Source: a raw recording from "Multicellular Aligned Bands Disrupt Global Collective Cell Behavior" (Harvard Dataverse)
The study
The authors confine primary pig aortic valve interstitial cells to small circular collagen islands and study how the cells organise and behave as a group over days in culture. The deposit also holds time-lapses and islands imaged daily with calcium depleted by EDTA.

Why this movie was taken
It is one of many untreated islands imaged about daily. The cells (type inferred from the paper; files are unlabelled) are on one microcontact-printed island, nominally 400 µm across, on a polyacrylamide gel of about 20 kPa, in DMEM with 10% FBS. Grey is 10x phase contrast; there is no fluorescent marker. Scale is about 1 µm per pixel (inferred). The four frames are culture days 1 to 4, at 0, 27.5, 50.8 and 80.1 h; day 1 is about 24 h after seeding. Per the paper, medium was changed every 48 h and a caspase dye (not shown) was added before imaging. The island was relocated and cropped each day, so position, focus and contrast vary, and single cells cannot be followed between frames. Background was evened out and one fixed contrast applied; any black margin is outside the camera field.

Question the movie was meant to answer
How are cells on a confined circular island arranged on successive days, and does that arrangement change?

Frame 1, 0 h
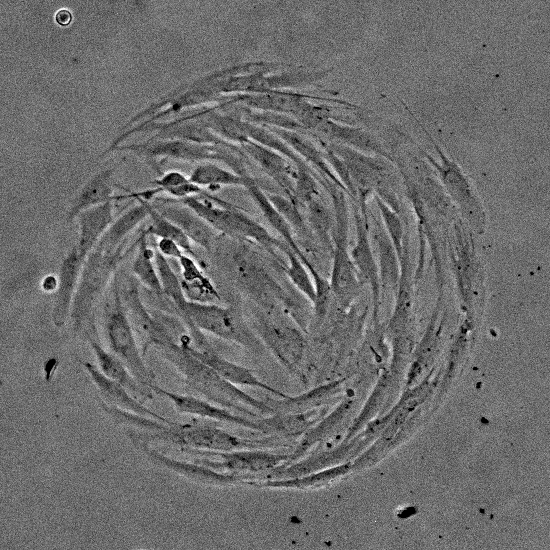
These are probably primary aortic valve interstitial cells, the fibroblast-like cells that maintain valve collagen and can become contractile myofibroblasts. Each cell grips the collagen through integrin adhesions, pulls on the compliant gel with actomyosin, and elongates along its line of tension. The surrounding gel lacks adhesive ligand, so the printed border confines the group. Crowded spindle cells tend to align with one another, while a curved edge favours cells lying along it. Both preferences cannot be met everywhere on a disc, so there must be places where orientation is ill-defined. The daily series asks how the cells settle this conflict, and whether the solution lasts as they divide, pull or die.

By day 1 the cells have already spread into a nearly confluent, ordered layer. Rim cells lie along the border in a ring several cells deep, almost continuous but still sparse in places at its outermost edge, as at the upper right. Inner cells run as a roughly parallel diagonal band. The two orientations meet at sharp angles near the band's ends, toward the upper left and lower right, and the cell directions wind there as two half-turn alignment defects, each well inside the border. A few compact, strongly refractile, granular cells sit near the upper-left junction; they may be poorly spread, piled on neighbours or dying, which phase contrast alone cannot decide.

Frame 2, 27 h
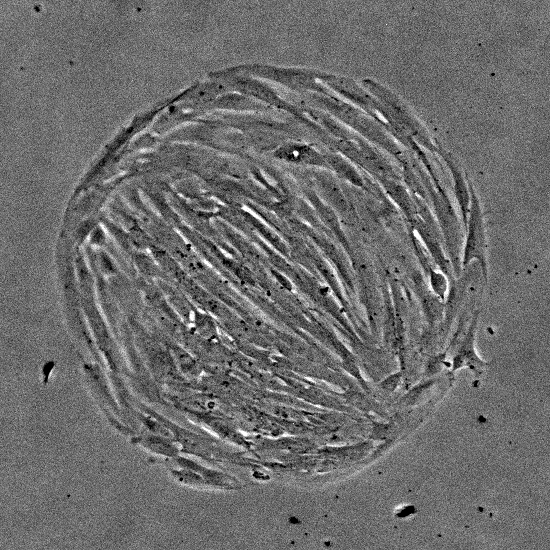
The island looks more crowded and its diagonal order has strengthened with little change of axis: inner cells now share one direction much more closely (alignment score about 0.87, against 0.61 on day 1, where 1 is perfect), and that direction shifts by no more than about 10 degrees. Slender, closely packed cells fill the interior, replacing the broader, flatter cells of day 1; serum-driven division is the likely reason, although no division is caught and focus may sharpen some cell borders. Crowding leaves spindle cells less room to lie across their neighbours, so they probably align by contact and pull along a shared axis.

The rim still curves around this band. It is thickest at the upper right, where cells have filled the outer edge that was sparse on day 1. The two defects now lie closer to the border, at about 0.87 of the radius on the left and 0.73 at the lower right, against 0.64 and 0.45 before. In a disc model whose edge cells must follow the border, bending cost alone rests both defects near 0.67 [PMC8767198]. Lying beyond that suggests mutual alignment is gaining on the edge's hold, though daily snapshots cannot show the path.

The refractile cells near the upper-left junction are no longer evident; they may have spread, moved or detached. At the right rim, one angular cell borders a sparser stretch, perhaps a local weakness in adhesion.

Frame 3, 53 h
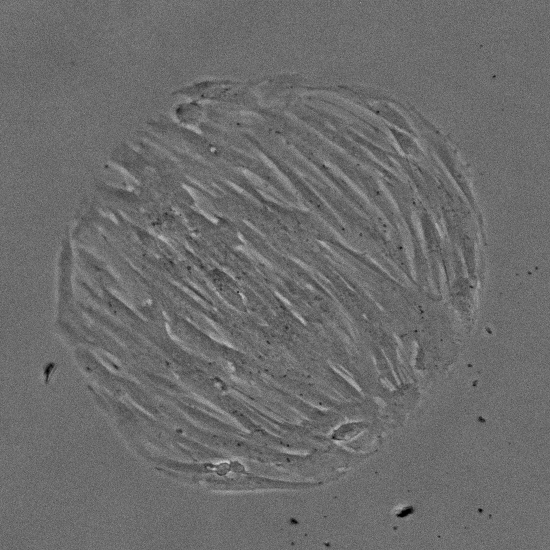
By day 3 the cells have largely settled the conflict in favour of mutual alignment. The diagonal order now spans most of the island on the same axis (interior alignment score about 0.96), and at the upper left the continuous rim of day 2 has given way to cells that meet the border nearly end-on. Rim cells persist where the border runs close to the diagonal, at the upper right and bottom, with an isolated spindle cell at the left. The upper-left defect is no longer distinct inside the layer, as if it had reached the edge, and the lower-right one survives at most close to the border. Contrast is low, but rim cells still show clearly elsewhere in the same view, so the upper-left rim has probably gone rather than been hidden. Its cells may have turned, been displaced or detached; the daily gap does not show which.

Both ends of the shared axis now look strained. The ragged upper-left margin lies roughly 10 µm inside its day 2 position. At the lower right, cells still converge, but the angular cell is gone and the indistinct margin is drawn in by perhaps 15 to 20 µm. Sustained pulling along the axis would probably load the adhesions at both ends, making these plausible sites of weakening. A few rounded cells near the edge could be dividing or dying. Lower contrast prevents a fair comparison of crowding.

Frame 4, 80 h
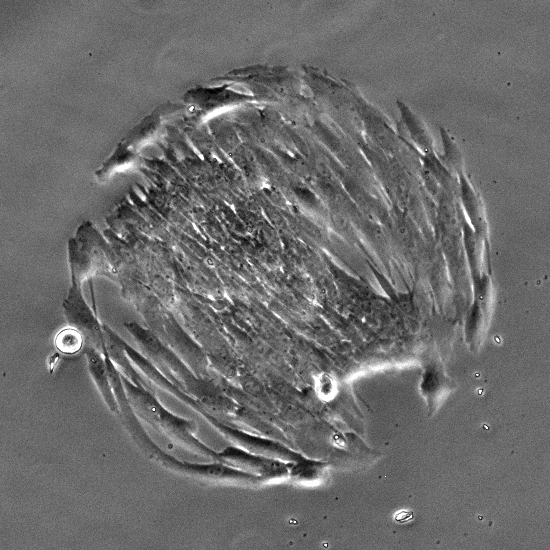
By day 4 the aligned layer has probably begun to pull itself off its island, with contraction beating adhesion at the ends of the shared axis. The indistinct lower-right margin of day 3 is now a deep notch reaching about 80 µm inward. Its smooth concave edge hangs between a cell still attached near the border and a tapered strand, as expected of a contractile sheet pinned at a few points, and its strong phase halo suggests a thickened, retracted margin. A smaller notch, about 35 µm deep, opens at the upper left, where the band also met the border end-on. This supports the earlier guess of axial loading, though death, lost collagen or medium changes could have weakened these sites. In other work, dense fibroblast sheets peel from their edges and shorten most along the direction of alignment [PMC13274700].

The interior keeps its diagonal axis but looks rougher and perhaps thicker. At the lower left, gaps separate the band from curved rim cells. Beside the upper-left notch, cells again lie along the border, outside bright-edged clefts, where cells met it end-on a day earlier. They may be remnants left attached as the sheet pulled inward, or cells that crept onto vacated collagen; the daily gap does not show which. Rounded cells at the margins could be dividing, dying or detaching.

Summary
Probable valve interstitial cells grip the collagen, pull on the gel and elongate along their line of tension. Two rules compete on a disc: cells align with their neighbours, and edge cells follow the curved border. On day 1 (0 h) both operate, with a rim several cells deep around a diagonal band and two alignment defects near the band's ends. By day 2 (27 h) the interior looks more crowded, probably through division, and both defects lie closer to the border. By day 3 (51 h) mutual alignment dominates: one diagonal axis spans most of the island, upper-left cells meet the edge nearly end-on, and the margin is slightly drawn in at both ends of the axis. By day 4 (80 h) that axis remains, but the cell layer is broken at both ends, by a lower-right notch about 80 µm deep and an upper-left one about 35 µm deep, with gaps opening beside the lower-left rim. Contraction overcoming adhesion is the likeliest cause; cell death or lost collagen could contribute, and no force was measured.

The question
The movie answers this partly. The arrangement does change: a curved rim around a diagonal band (0 and 27 h) becomes a mostly single-axis layer (51 h), which then loses its intact margin (80 h). Interior alignment rises from about 0.61 to 0.87 and 0.96, then eases to about 0.89, while the axis shifts by only about 10 degrees. Rim-following cells never vanish, especially at the upper right and bottom, and some lie beside the upper-left notch at 80 h, either remnants or new arrivals. Three other untreated islands in the series follow the same order of events: rim plus inner order, one shared axis, then openings by day 3 or 4. One of them is reduced to a compact clump and a few scattered cells by day 4. Daily snapshots cannot show whether cells turned, moved, divided or were replaced, nor the paths of the defects.

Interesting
First, the layer opens where the aligned cells meet the border end-on. In this island and the three others, the line through the openings lies within about 15 degrees of the cell axis, although the axes differ between islands. Axial tension may therefore predict where detachment starts. Confidence is moderate to high for the placement, from four islands, and moderate for the cause, since rim loss or defects at the same sites could also weaken them. Traction force microscopy with time-lapse would test it. Blebbistatin should be given from day 2, before any opening, because detaching fibroblast sheets can still shorten under acute ROCK inhibition, apparently through tension already stored [PMC13274700].

Second, the lower-right notch has a smooth, concave edge between anchored points. In single cells, such arcs reflect a balance of line tension in an edge bundle and tension in the cell body [PMC8391736]; a sheet may do the same with a multicellular actomyosin cable. Confidence is moderate for tension, low for a cable. Actin and phospho-myosin staining plus laser cutting of the edge would test it.

Third, the axis visible at 0 h persists for 80 h, and the other islands also keep their own axis once it is established. These axes point in clearly different directions, which argues against a bias shared by all prints or gels. Early alignment may instead be self-reinforcing, perhaps through matrix the cells deposit, or set by local flaws in each print. Confidence is high for persistence, low for cause. Imaging fibronectin and collagen, and reseeding decellularised islands, would separate these.

